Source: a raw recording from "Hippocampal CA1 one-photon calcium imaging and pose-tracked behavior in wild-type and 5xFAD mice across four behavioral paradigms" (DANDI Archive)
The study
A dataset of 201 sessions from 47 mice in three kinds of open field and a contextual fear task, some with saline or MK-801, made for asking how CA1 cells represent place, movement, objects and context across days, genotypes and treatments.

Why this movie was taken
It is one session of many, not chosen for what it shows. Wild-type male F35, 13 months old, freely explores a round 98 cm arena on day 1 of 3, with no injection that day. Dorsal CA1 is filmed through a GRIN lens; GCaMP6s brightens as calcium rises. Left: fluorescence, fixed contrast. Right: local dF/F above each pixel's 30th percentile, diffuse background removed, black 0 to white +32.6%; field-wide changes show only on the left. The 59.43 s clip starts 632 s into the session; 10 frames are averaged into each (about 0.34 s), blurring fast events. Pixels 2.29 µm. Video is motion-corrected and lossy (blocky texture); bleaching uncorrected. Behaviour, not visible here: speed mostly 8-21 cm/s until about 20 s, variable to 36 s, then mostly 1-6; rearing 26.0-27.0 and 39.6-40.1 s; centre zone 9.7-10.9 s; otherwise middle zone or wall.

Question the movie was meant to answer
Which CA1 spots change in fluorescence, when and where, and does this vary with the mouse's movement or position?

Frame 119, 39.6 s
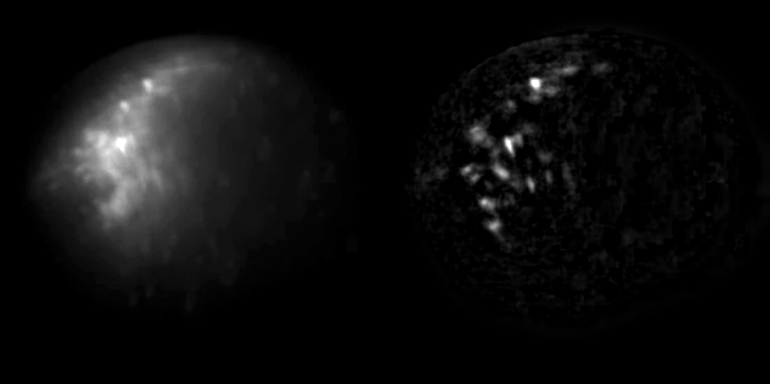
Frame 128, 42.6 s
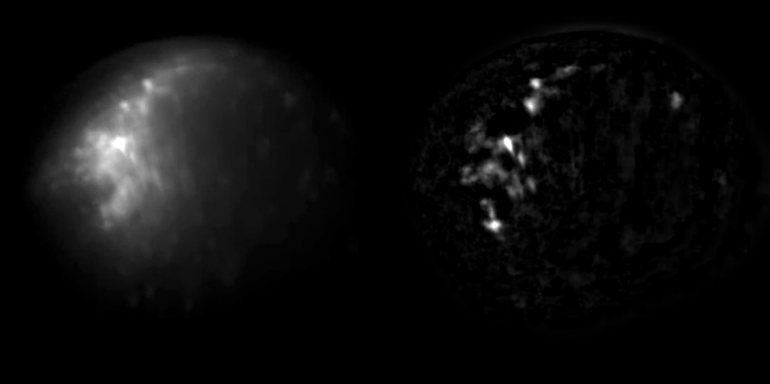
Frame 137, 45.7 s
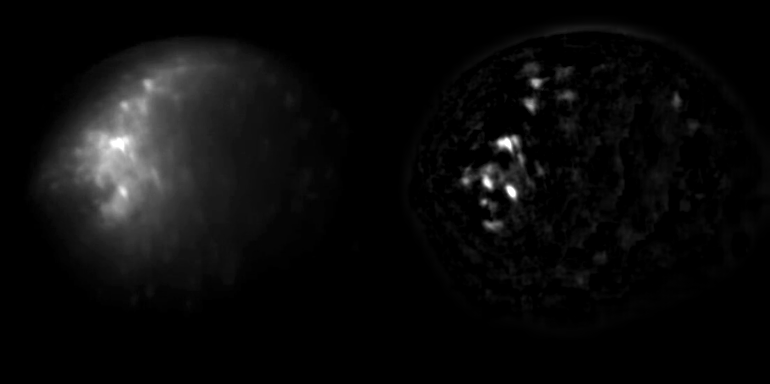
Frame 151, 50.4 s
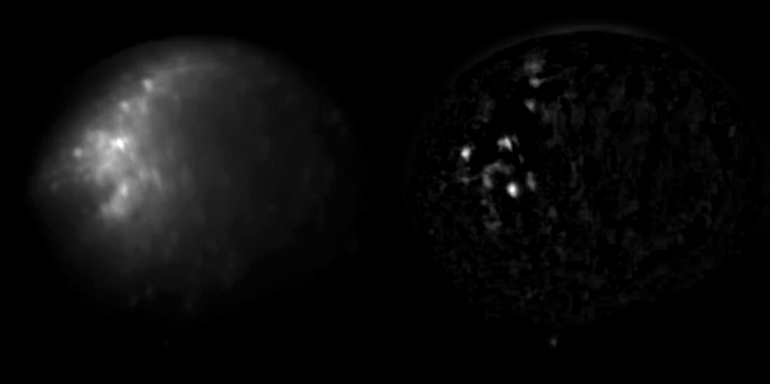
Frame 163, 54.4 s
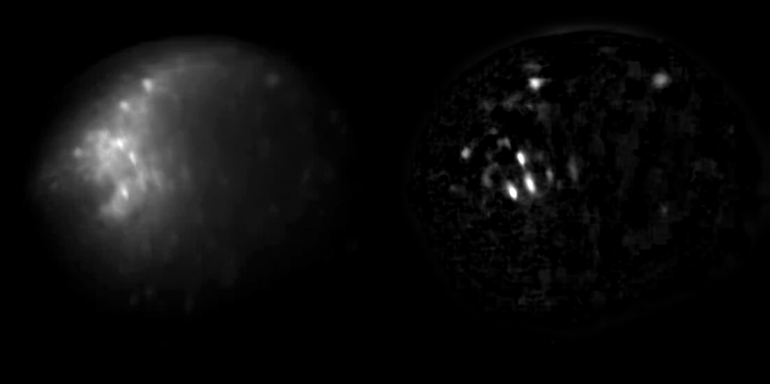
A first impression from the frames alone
The same four neighbouring sites are recruited twice, first spread over about 6.5 s and then within about 2 s. Seen: between 36 and 43 s the sites come on one by one: inner source about 36.5 s, inward neighbour 38.9 s, elongated source 40.6 s, first burster 43 s. Between about 51.7 and 53.7 s all four are active again at matching positions, in a different order and a much shorter window. The notes tested how tightly onsets cluster and found nothing beyond chance, but not whether the same members return. Inference: this could be a recurring CA1 ensemble. It could also be a few easily detected cells that happen to repeat.

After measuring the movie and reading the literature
Four cells brightening twice may be coincidence
Four spots in a mouse's hippocampus brighten one by one and then again about 12 seconds later, but the overlap is within what most shuffles of the recording give, so one minute of film does not show that they form a recurring team.

First, the limits. The clip cannot settle whether these four sites form an ensemble: planted groups of four were detected only at chance level, while eight were found in 90% of trials. Place and head-direction tests cannot be run because position is not supplied. Some comparisons also go against my reading and are given below.

The brightenings are real. Each site has a compact footprint in raw fluorescence; motion stays under 0.5 px and there is no field-wide step. The first sequence is as described, 36.3 to 43.0 s. The second is looser than claimed, 51.7 to 54.4 s. Two of the four sites clearly have the same footprint both times; the burster probably does; the inward one is dim. Nor is it a clean repeat: the burster never returned to baseline and the inner source fired apart from the set at 46.7 s.

Does the same membership return beyond chance? Of 43 blindly detected sites, 14 start in the first window and 8 in the second; 4 are shared, the reader's four. Identity shuffles give 2.6 (p=0.22), independent time shifts 2.05 (p=0.137), and nearby sites alone p=0.175. Against this, jitter of up to 10 s gives 1.40 (p=0.037), though p=0.150 with a wider second window. The clip holds 798 recurring foursomes, more than independent shifts (317, p=0.010) but not more than jitter (577, p=0.123). This foursome is rare by itself, 1.2% of shifts, and its four sites are closer together than most, but both were noticed after looking. Its traces correlate at r 0.56, entirely through slow change: r is 0.00 to 0.03 after detrending.

My reading, an inference: chance overlap 65%, shared slow or behavioural drive 20%, small ensemble 10%, optical mixing or motion 5%. Across the six movies opened, repeating pairs exceed full shifts in four, and jitter does not remove this in three of the other movies, so some faster co-activity or optical mixing exists in those clips; it does not single out this set.

Processing: averaging 10 frames cannot create the rises but hides order below 0.34 s. One-photon projection can blend neighbours, and the local baseline on the right panel can hide weak activity, so I measured the left panel. Choosing 60 s of 12 min, and then two windows within it, could by itself produce an apparent repeat.

Repetitive CA1 group activity in the first 60 s of a novel context is already published (PMC6570652); nothing new is established here.

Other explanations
1. Shared slow or behavioural drive (about 20%). For: the four-site correlation is entirely slow; three of the four sites have their largest signals after 36 s, when the mouse is mostly slow; episode 2 is in a 6 cm/s bin between 2 cm/s bins. Against: episode 1 is mostly 2-3 cm/s; one clip, one behavioural change. Position and head direction are not in the clip: untested.
2. Small recurring ensemble (about 10%). For: nearby sites, overlap above jitter (p=0.037). Against: no fixed order, inner fires apart at 46.7 s, 10 of 14 episode-1 sites do not return, 4 of 8 episode-2 sites are new, only 1 of 6 pairs coincides within 2 s twice.
3. Optical crosstalk or shared out-of-focus light (about 4%). For: one-photon, 45-96 um apart; a 3.7-grey inward rise at 53.3 s beside the inner source; compact foursomes with high correlation exceed shuffles in 3 of 6 movies at p<0.02, not in main (p=0.103). Against: separate footprints and start times; frame-to-frame changes correlate only -0.22 to 0.24.
4. Motion or display scaling (about 1%): shifts under 0.5 px; same rises in the left panel.

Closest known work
Nearest: PMC6570652 (opened passages): one-photon CA1; engram cells show more repetitive activity than non-engram and shuffled cells in the first 60 s of a novel context, with NMF sub-ensembles that reappear. Same: recurrence of co-active CA1 groups within a minute. Differs: tagged cells, tested ensembles. What is left as new here: nothing established.
PMC6971911 (opened passages): repetitive synchronous CA1 activity and NMF ensembles; 1 s windows, genotype comparison.
PMC3964823 (opened passages): spontaneously correlated CA1 cells cluster in space (72 vs 107 um); two-photon, head-fixed.
PMC12933062 (opened passages): no anatomical clustering of CA1 place or object cells in freely moving mice.
PMC12517686 (opened passages): synchronous CA1 ensembles of about 25 ms, far faster than here.

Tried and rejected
Motion, brightness step. Population burst at 53-54 s: 7 sites, below the shuffle mean maximum 9.6. Largest recurring set in main 9 vs 6.9, p=0.042; rec_16239886 p=0.030; other four p=0.23-0.66, uncorrected. Repeating pairs exceed full shifts in 4 of 6 movies at p<0.01. Split by distance in main: near 11 vs 8.5 (p=0.21), far 93 vs 73 (p=0.008); the ratios are alike, so the earlier statement that the excess lies mainly in far pairs is withdrawn. Jitter weakens it in main (far p=0.076) but not in rec_16239854 (far p=0.010), rec_16239800 (far p=0.012) or rec_16239704 (near p=0.028). So slow drift does not explain all pair excess in the dataset. A check failed on a missing module.

